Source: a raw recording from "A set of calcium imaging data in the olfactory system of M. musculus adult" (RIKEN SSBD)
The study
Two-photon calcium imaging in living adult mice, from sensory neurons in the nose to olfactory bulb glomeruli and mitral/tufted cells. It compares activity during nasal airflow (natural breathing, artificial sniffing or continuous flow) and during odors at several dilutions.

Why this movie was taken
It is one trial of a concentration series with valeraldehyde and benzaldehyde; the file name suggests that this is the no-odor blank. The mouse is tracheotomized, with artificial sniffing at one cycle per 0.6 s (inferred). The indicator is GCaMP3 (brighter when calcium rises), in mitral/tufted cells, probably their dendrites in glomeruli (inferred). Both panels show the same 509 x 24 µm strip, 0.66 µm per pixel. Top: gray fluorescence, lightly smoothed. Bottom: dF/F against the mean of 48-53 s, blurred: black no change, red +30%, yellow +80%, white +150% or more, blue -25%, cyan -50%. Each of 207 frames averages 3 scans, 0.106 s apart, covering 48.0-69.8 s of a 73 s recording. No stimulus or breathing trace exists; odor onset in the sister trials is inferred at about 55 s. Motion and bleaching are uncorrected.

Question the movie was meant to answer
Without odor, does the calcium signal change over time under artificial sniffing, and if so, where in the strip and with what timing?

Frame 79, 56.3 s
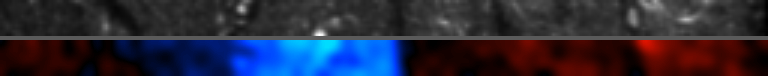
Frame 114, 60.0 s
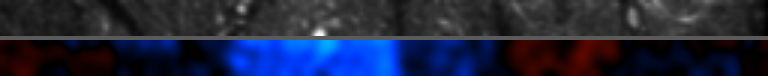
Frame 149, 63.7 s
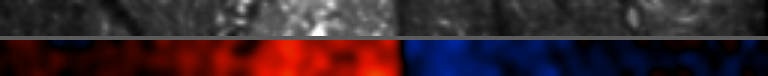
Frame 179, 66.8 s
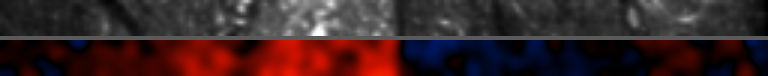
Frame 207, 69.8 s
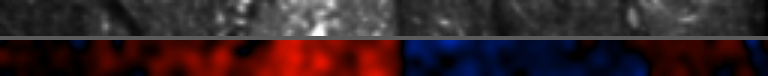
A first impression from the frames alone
Release within one sniff upstroke, followed by an overshoot that fades over seconds. Seen: the signal goes from about 25% below the mean at 61.1 s to about 31% above by 61.5 s and 42% at 62.0 s. The cycle average then declines over about 8 s while the sniff swing stays nearly unchanged. A switch-like onset with slow decay of the baseline alone separates a tonic from a phasic component. Inference: if input had been withdrawn, sensory neurons or their terminals could recover from adaptation and respond afresh when it returns. Disinhibition is the alternative; intrinsic rebound alone is unlikely to last this long.

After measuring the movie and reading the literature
Silenced glomerulus rebounds in one sniff, then settles
In one trial labelled as having no odor, one smell-processing unit of a mouse's olfactory bulb was silenced for 6 seconds, then jumped above its normal level within about one sniff and settled over several seconds, at the time when odor switches off in sister trials, so this "blank" probably contained a real stimulus or valve event.

The evidence is one release event, in one glomerulus-sized domain of one mouse, in the only blank. The tests that would settle its cause (stimulus trace, repeated blanks, imaging of sensory terminals, receptor block) cannot be run here, so mechanism is inference.

What is seen: the central domain is silenced for about 6 s and then released, from -35% at 61.14 s to +44% at 61.46 s, three frames inside one sniff upstroke. The cycle mean peaks near +38% and settles with a time constant of 3-5 s. The sniff swing falls only 7% while the mean falls 74%, though its decline is significant and it stays above its earlier level. Frame averaging and smoothing can blur such a rise but not create it. Motion, saturation and repeated frames are excluded as far as one channel allows.

What the first reader could not see is that the blank is probably not stimulus-free. Five of six domains first change at 55.2-55.6 s, as do 22 of 24 domain-trials with odor. Release falls at 61.36 s, within the 61.25-61.89 s range of abrupt changes in 15 of 24 odor domain-trials. Against this, only two of six blank domains change abruptly then. A trace odor, solvent, air-stream change or mislabelled file is inferred. Airflow did not stop: neighbours keep their sniff swing.

The overshoot is not a simple consequence of suppression. Only 3 of 9 suppressed domain-trials overshoot; the left neighbour dips 16% and peaks at 50%; the central domain in valeraldehyde 1:100 is suppressed 43% and creeps back without overshoot. The full sequence repeats in 0 of 4 other movies. Disinhibition, a change at the receptor, and a transient at switch-off remain; intrinsic rebound as sole cause is unlikely.

The separation of tonic and sniff-locked parts holds in both overshoots of the central domain (in valeraldehyde 1:900 the swing grows as the mean falls, r -0.88) and is not general: in the left neighbour both fall together (r 0.93). Sensory adaptation fits that neighbour better than the centre. Non-linearity of the indicator is uncontrolled.

The nearest paper opened, PMC3578271, reports rebound firing in 4 of 7 odor-inhibited juxtaglomerular neurons; mitral-cell off-responses are also known (PMC4219419). What is left as new is the decomposition in a glomerular mitral/tufted signal, in two glomeruli. The source paper could not be read. I score this a well-measured single case of a known kind. Its most useful message is a caution against using this file as a no-stimulus control without stimulus records.

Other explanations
1. Airflow stopped and restarted: against, because swing persists at similar phase in D (0.29 before; 0.32, 0.25 during) and F (0.25; 0.34, 0.33) and rises in E (0.08; 0.15, 0.17). 3%.
2. Sensory-neuron recovery from adaptation (first reader's lead) or receptor-level inhibition: fits a decay over seconds. Against recovery: C's swing already returns from 0.03 to about 0.2 before release, and after release it falls only 7%. B behaves more as this account predicts (r 0.93). 35% together (the 35% above).
3. Disinhibition or network rebound: fits E and F being raised while C is low. Against: suppression beyond -0.10 is followed by overshoot above +0.12 in only 3 of 9 domain-trials (C and B in the blank, B in Val100), and B overshoots more than C after a smaller dip. 45%.
4. Intrinsic membrane rebound as sole cause: decay of 3-5 s is long and overshoot does not scale with suppression across domains. Within C, deeper-suppressed columns do overshoot more (r -0.50), which is in its favour but may be shared dF/F gain. Included in 3, at most 5%.
5. Odor or valve transient at switch-off: B and C are odor-excited at onset in 4 of 4 odor trials, and B peaks 1-2 sniffs after release. 20%.
6. Motion, laser or display artefact: about 2%.

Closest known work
PMC3578271 (passages opened) is the nearest: in anesthetized mice, juxtaglomerular neurons show OFF responses, and in 4 of 7 odor-inhibited neurons the end of odor caused rebound firing above prestimulus level, variable within a neuron. Same: suppression, rapid resumption, inconsistent overshoot. Differs: juxtaglomerular cells, known odor, free breathing. Left as new: the overshoot in a mitral/tufted glomerular signal (cell type inferred) under artificial sniffing, and its tonic versus sniff-locked decomposition.
PMC4219419 (passages opened): occasional mitral-cell off-responses; none in almost 1000 tufted-cell/odor pairs. Somata, low-pass filtered.
PMC8127944 (passages opened): assumes, citing others, that inhibition can give rebound excitation in tufted cells.
PMC8059884 (passages opened): suppressed mitral/tufted calcium often comes with reduced glutamate; glutamate can be tonic or sniff-coupled. No overshoot in passages read.
PMC6397952 (passages opened): mitral/tufted cells signal concentration decrements. Spikes, known steps.
PMC7335155 and PMC13116878 (passages opened): inhibitory sensory-neuron responses; basal activity depends on airflow. No overshoot in passages read.
PMC4585128 (not opened; abstract): habituation reflects reduced peripheral input.

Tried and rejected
Airflow stop. Motion, bleaching, saturation, duplicate frames. A common multiplicative gain for mean and swing in C. Overshoot as a function of suppression across domains (3 of 9); D in the blank (-0.11) is a marginal member of the nine. The release detector missed Val900 in 4 of 6 domains and gave 1 of 30 hits in mid-episode in the blank, so it is imperfect. A shift measurement failed on a software argument (redone) and one script on syntax (redone). Sister strips were registered at r 0.88-0.92 with shifts of 9-21 px; domains were drawn by eye and may each be one glomerulus or part of one, and A mixes domains near its border.

